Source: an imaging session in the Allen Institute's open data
# The first hour with eight new pictures: for each, a few deep cortical cells take a growing share of the response

One excitatory cell in this mouse's primary visual cortex barely reacted when a certain photograph first appeared. It brightened by 2%. Six minutes later the same photograph brightened it by about 30%, and after an hour by 42%. Another cell answered one picture from the first minutes, ignored a second, and then slowly acquired the second as well. Others began strong and faded. Throughout, the average response of the population hardly moved.

This session caught a circuit meeting eight pictures for the first time, and its steady average hid a large redistribution of work. It also held a behavioural surprise. The mouse seemed to miss most of the picture changes it was trained to report, yet on about half of those misses it stopped dead.

## The circuit and the task

The 134 cells lay 375 µm below the surface, roughly at the top of layer 5, in a patch about 350 by 400 µm. Excitatory cells at this depth combine input from the thalamus and the upper layers. They send the result to other cortical areas, the striatum and the midbrain. The cells carried the calcium indicator GCaMP6f and were imaged 31 times a second. Responses below are given as percentage brightening, with the glow of surrounding fibres (the neuropil) removed, or as calcium events, the sharp rises that mostly mark bursts of spikes.

The mouse, a four-month-old female, was head-fixed on a running disc. A picture flashed for 250 ms every 750 ms, repeated for a run of about a dozen flashes, and then changed. Licking promptly after a change earned water. Two hundred flashes were left out at random. She had learned the task with other pictures, and now saw each new one 530 to 611 times in an hour. She ran for 77% of that time.

The basic visual response was fast and selective. The tissue began to brighten about 80 ms after picture onset, and calcium events peaked near 180 ms. Eighty-six cells had a clear response to the onset of at least one picture, meaning a consistent brightening of 2% or more. Of these, 47 answered one picture, 23 answered two and 16 answered more. That makes 146 pairings of a cell with a picture. Most of the remaining 48 cells were visual too: 36 of them responded reliably to a film shown afterwards.

All measurements come from this one session in one mouse. Published results and guesses are marked as such.

## 1. Half of the responses changed while the total stayed level

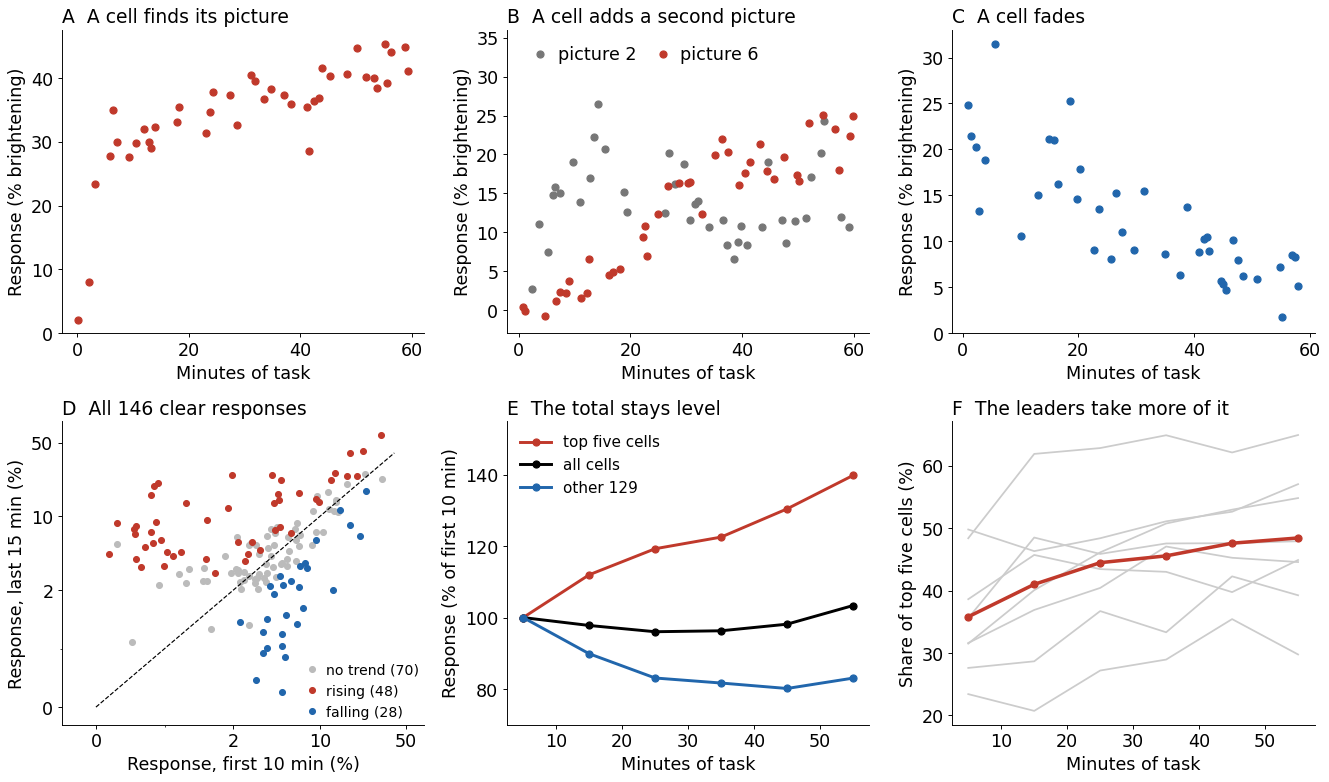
Of the 146 responses, 76 rose or fell progressively during the hour. With the order of runs shuffled, no more than three ever did. In the top row of the figure, each dot is one run of a picture.

The 48 rising responses went from an average of 4.9% in the first ten minutes to 13.2% in the last fifteen. The 28 falling ones went from 7.5% to 3.2%. A few cells did most of their growing within five minutes (panel A), while the mouse was starting to run and her gaze was settling. The typical rise was half complete at 23 minutes, after roughly 200 views of the picture. The excess of rises depends on which cells are counted. Among responses that were already clear at the start, falls outnumbered rises by 44 to 18.

A firmer result is that the response became concentrated. In the first ten minutes, the five cells most responsive to a picture supplied 36% of the population's summed brightening to it. In the last ten minutes, the top five supplied 48%. The exact share depends on how activity is measured, but it increased for all eight pictures (grey lines in panel F). The leading five responses, chosen afresh in each period, grew by 40%, the rest shrank by 17%, and the total changed by 3%. Single cells also became choosier, mostly in the first twenty minutes. On a scale where 0 means equal responses to all pictures and 1 means a response to only one, the 47 cells responsive at both ends of the hour moved from 0.75 to 0.83.

The leaders themselves changed, and the original ones gained only about 10%. Just 21 of the 40 top-five places were held by the same cell at the start and the end, compared with 31 between the last two ten-minute periods. Seven of the 35 strong responses at the end (above 10%) had started below 3%. Only one of the 25 strong responses at the start collapsed that far.

Other work has found a similar end point. In this task, upper-layer excitatory cells are more selective for well-trained pictures than for new ones, though less active overall (Garrett and colleagues, eLife, 2020). In monkey inferotemporal cortex, familiarity raises a cell's best response while lowering its average one, which a model explains by stronger recurrent connections and weaker feedforward input (Lim, eLife, 2019). My guess is that this session shows the beginning of such a process. Repeatedly active inputs would strengthen, while shared inhibition held the total constant and pushed weaker responses down. No synapses or inhibitory cells were observed here.

## 2. The changes belong to particular pictures in particular cells

The tissue slid about 10 µm sideways during the hour and may also have moved in depth. A cell drifting into focus should gain in all its responses together. Yet in cells that answered several pictures, the trend for one said little about the trend for another (correlation 0.14). The cell in panel B went from 1% to 22% for one picture and only from 13% to 16% for another. Six cells had one response rise and another fall. Resting brightness changed by at most 12% and was only weakly related to the trends: 16 of the 38 cells with a rising response actually dimmed. The neuropil cannot have supplied the gains, since its response fell by 14%.

Running and arousal did affect these cells. Population responses were 21 to 38% smaller when the mouse stood still, depending on the measure, and her pupil area grew by about 30% over the hour. The slow changes survived both. At matched pupil size, the rising responses still doubled, from 5.6% to 11.7%. They were larger in a standing mouse in the second half-hour (10.2%) than in a running mouse at the start (5.4%). After allowing for speed, pupil size and eye position together, nearly all the trends kept their direction and about 60% remained significant.

Eye position is the strongest remaining rival, because a shifted gaze puts a different part of each picture on a cell's receptive field. More than half of the responses varied with sideways glances. The pupil's centre also crept vertically by about an eighth of its radius, and about as far sideways. It moved mostly in the first twenty minutes, when the responses also changed fastest. Between minutes 20 and 55 it held nearly steady, and 15 responses still showed significant trends. On early and late flashes with matching eye position, the rising responses still doubled. Gaze may therefore explain part of the change, although probably not all. Ordinary drift unrelated to learning also remains possible, since no familiar pictures were shown for comparison.

## 3. Five cells can name the picture, and the early code stays readable

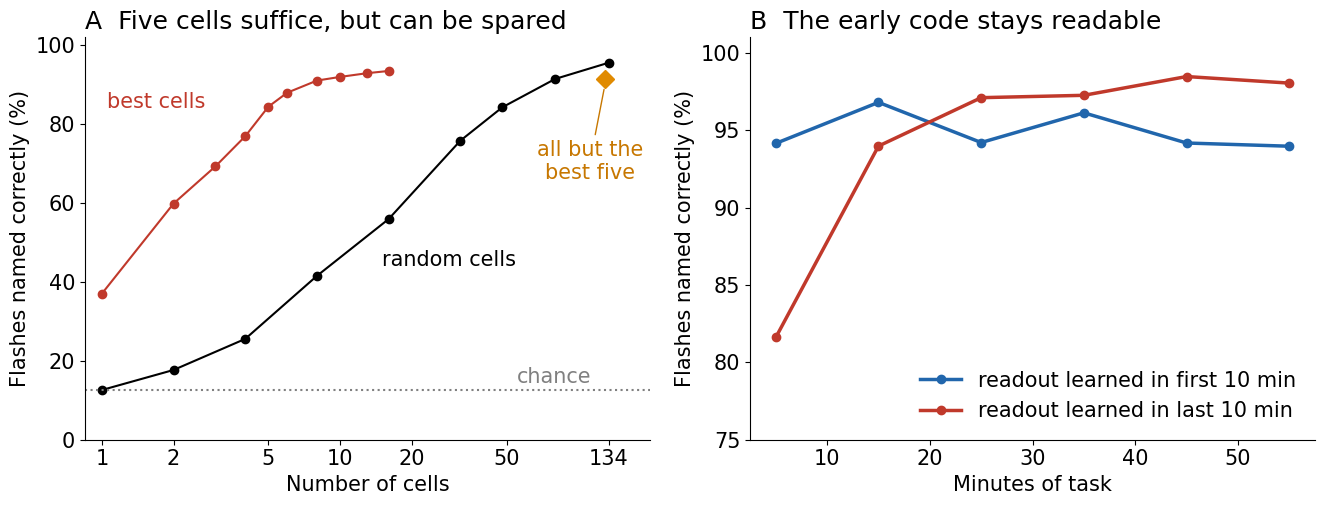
A weighted sum of all 134 cells identified the picture on 95% of single flashes it had not been trained on, where guessing gives 12.5%. The information was very unevenly spread. Eight random cells gave 42%, 32 gave 76% and 48 gave 84%. The best five alone gave 84%, and the best ten gave 92%. The most informative cell produced a calcium event on 94% of flashes of its favourite picture and on 11% of the others. Four of the best five were among the cells whose responses rose.

The code did not depend on those five, since the other cells reached 91% without them. Even the neuropil alone gave 87%, so its leftover glow may help the weakest cells.

Accuracy during running improved from 94% in the first ten minutes to 98% in the last ten. A readout fixed in the first ten minutes still scored 94% at the end. The reverse worked less well: a readout learned at the end scored 82% on the opening minutes. This fits the pattern above, in which strong early responses mostly survived and new ones joined them. A downstream area could keep its original connections through all this change and lose little, although it would miss the improvement.

## 4. A separate, fast adaptation marks each change

On a scale of seconds, the cells behaved as expected for this task. A changed picture evoked 1.4 times the brightening of the preceding repeat, and twice the event activity. About 11 cells produced an event on a change, against four on a late repeat. Most of the excess was gone by the third flash. Forty-two of the 146 responses weakened significantly with repetition, and six strengthened. A single omitted flash made the next response 25 to 30% larger, so the circuit recovers appreciably in just over a second.

Short-term depression of input synapses is a likely cause. A published model built on it reproduces both the adaptation and some of the behaviour in this task (Hu and colleagues, PLoS Computational Biology, 2021). Here the boost at changes persisted to the end of the hour. How much a response adapted within seconds said little about whether it would rise or fall over the hour (correlation −0.14, not significant). The fast and slow changes may therefore have different mechanisms.

## 5. Many missed changes stopped the mouse

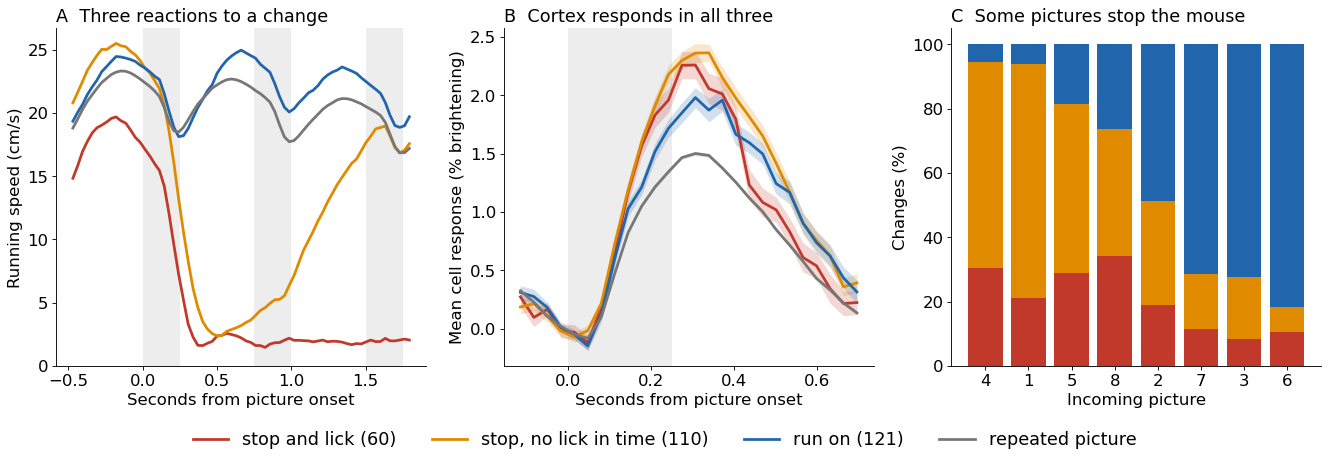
Judged by licking, the mouse did badly. She reported 68 of 311 changes (22%) and licked on 3 of 45 sham changes, in which the picture stayed the same. Her legs showed that she detected far more.

She was running when 291 of the changes arrived. On 60 she stopped and licked, and on 121 she ran on. On the other 110 she stopped without licking in time, typically dropping from 25 to 2 cm/s and setting off again about a second later. Only 20 of those stops were followed by a late lick. Counting a halving of speed as a stop, she stopped on 48% of her misses, against 8% of ordinary repeats and 1 of 38 sham changes. Braking was evident by about 200 ms, well ahead of the typical lick at 550 ms.

The incoming picture mattered greatly. Two pictures stopped her 94% of the time, and three others only 21 to 29% of the time. The same four pictures led in both halves of the session.

The recorded cells registered the change whatever she did. Their response was 1.5 times that to a repeat when she stopped and licked, 1.6 times when she only stopped, and 1.3 times when she ran on. Even when she ran on, they identified the new picture 98% of the time. The pictures that stopped her most tended to drive this patch harder (correlation 0.5, and above 0.7 for the earliest brightening), but eight pictures are too few to be sure.

For a given picture, the cells' activity separated stops from run-ons only weakly. It scored 0.64 on a scale where 0.5 is chance and 1 is perfect. Even that could reflect the movement itself, because the brain had begun to shift by 150 ms and activity up to then scored close to chance. Picture identity alone scored 0.81. Once she had stopped, the cells' pattern did not reliably predict whether she would lick (0.54), although summed events were slightly larger before licks. Her earlier speed predicted it better (0.74): she licked more often when she had been running slowly. Licking also came in bouts. She reported 37% of changes within ten seconds of her last lick and 9% after a pause of over half a minute, yet stopped about equally often in both cases.

A stop without a lick therefore seems to be a failure to act, arising beyond this patch of cortex. When she ran on, a weaker visual signal may also have played a part. Projections from visual cortex to the superior colliculus are known to control a brief, light-triggered arrest of running (Liang and colleagues, Neuron, 2015). That pathway is a candidate for the stop, with a later step deciding the lick. The stop could equally be a learned preparation to drink, and the targets of these cells are unknown.

## 6. A few cells answer after the picture has gone

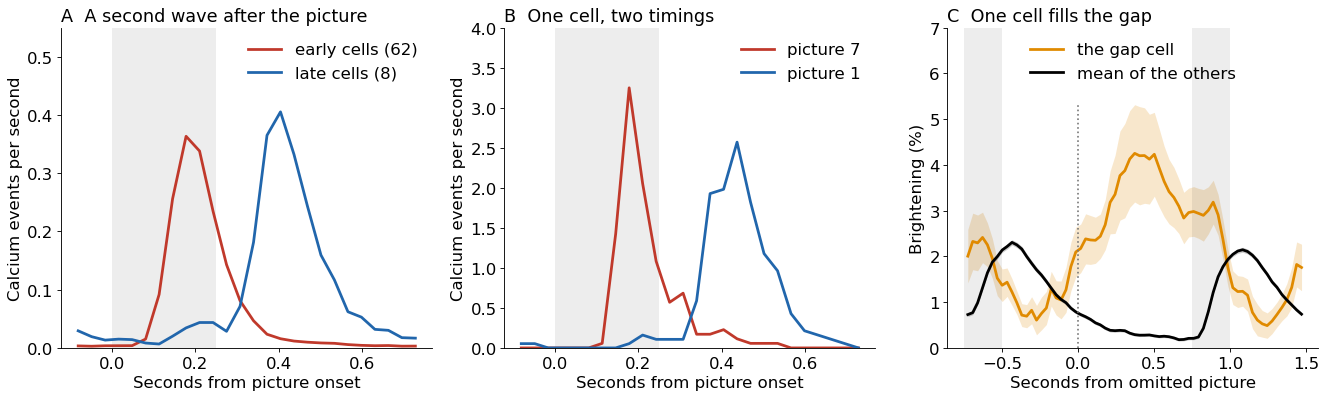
Among the 99 cells active enough to time, 62 fired mainly during the picture. Eight formed a second wave that peaked at 400 ms, about 150 ms after the picture vanished (grey bands mark the picture). These late cells were much less selective. Their activity was spread over the equivalent of 4.9 pictures, against 1.9 for early cells. They were almost silent when a flash was omitted, so they follow the picture rather than its rhythm. They probably respond to the return of the grey screen, or rebound from inhibition. With only one flash duration, a long fixed delay cannot be excluded.

The late wave also depended on what the mouse did. When she stood still, it shrank to about a third of its usual size. The late cells also brightened less on changes that stopped her than on those she ran through. Braking may withdraw the extra gain that running provides in time to affect the second wave, although tissue movement could contribute.

Two cells stood out. One fired at about 180 ms for one picture and at about 440 ms for another (panel B). Its timing thus distinguished two pictures that a simple count of its events would confuse. A receptive field excited by the arrival of one pattern and by the removal of an opposite pattern would behave this way.

The other was the only cell significantly more active during omissions than during pictures (panel C). The population as a whole fell to about a tenth of its usual event activity in these gaps. This cell produced an event in about one omission in eight, and its activity was some six times its level during prolonged grey. Its rise began before the missing picture was due, which suggests a slow release from suppression more than a signal of surprise.

## 7. Neighbours share little

Cells within 50 µm of each other preferred the same picture in 10% of pairs, no more often than cells farther apart (12 to 15%). Similarity of tuning declined only faintly with distance, from a correlation of 0.08 within 25 µm to −0.03 beyond 200 µm. With the shared glow of the neuropil removed, flash-to-flash fluctuations were almost independent, with correlations of about 0.005, or 0.02 between cells answering the same picture. The closest pairs reached 0.03, and these may share some light.

The slow changes were just as scattered. Whether a cell's best response rose or fell was unrelated to what its nearest responsive neighbour did (correlation 0.03). This fits the intermingled arrangement of preferences known in mouse visual cortex. It also suggests that the redistribution depended on the particular inputs of each cell more than on its place in the tissue. Changing synapses would produce such a pattern, but so could a shift of gaze acting on many different receptive fields.

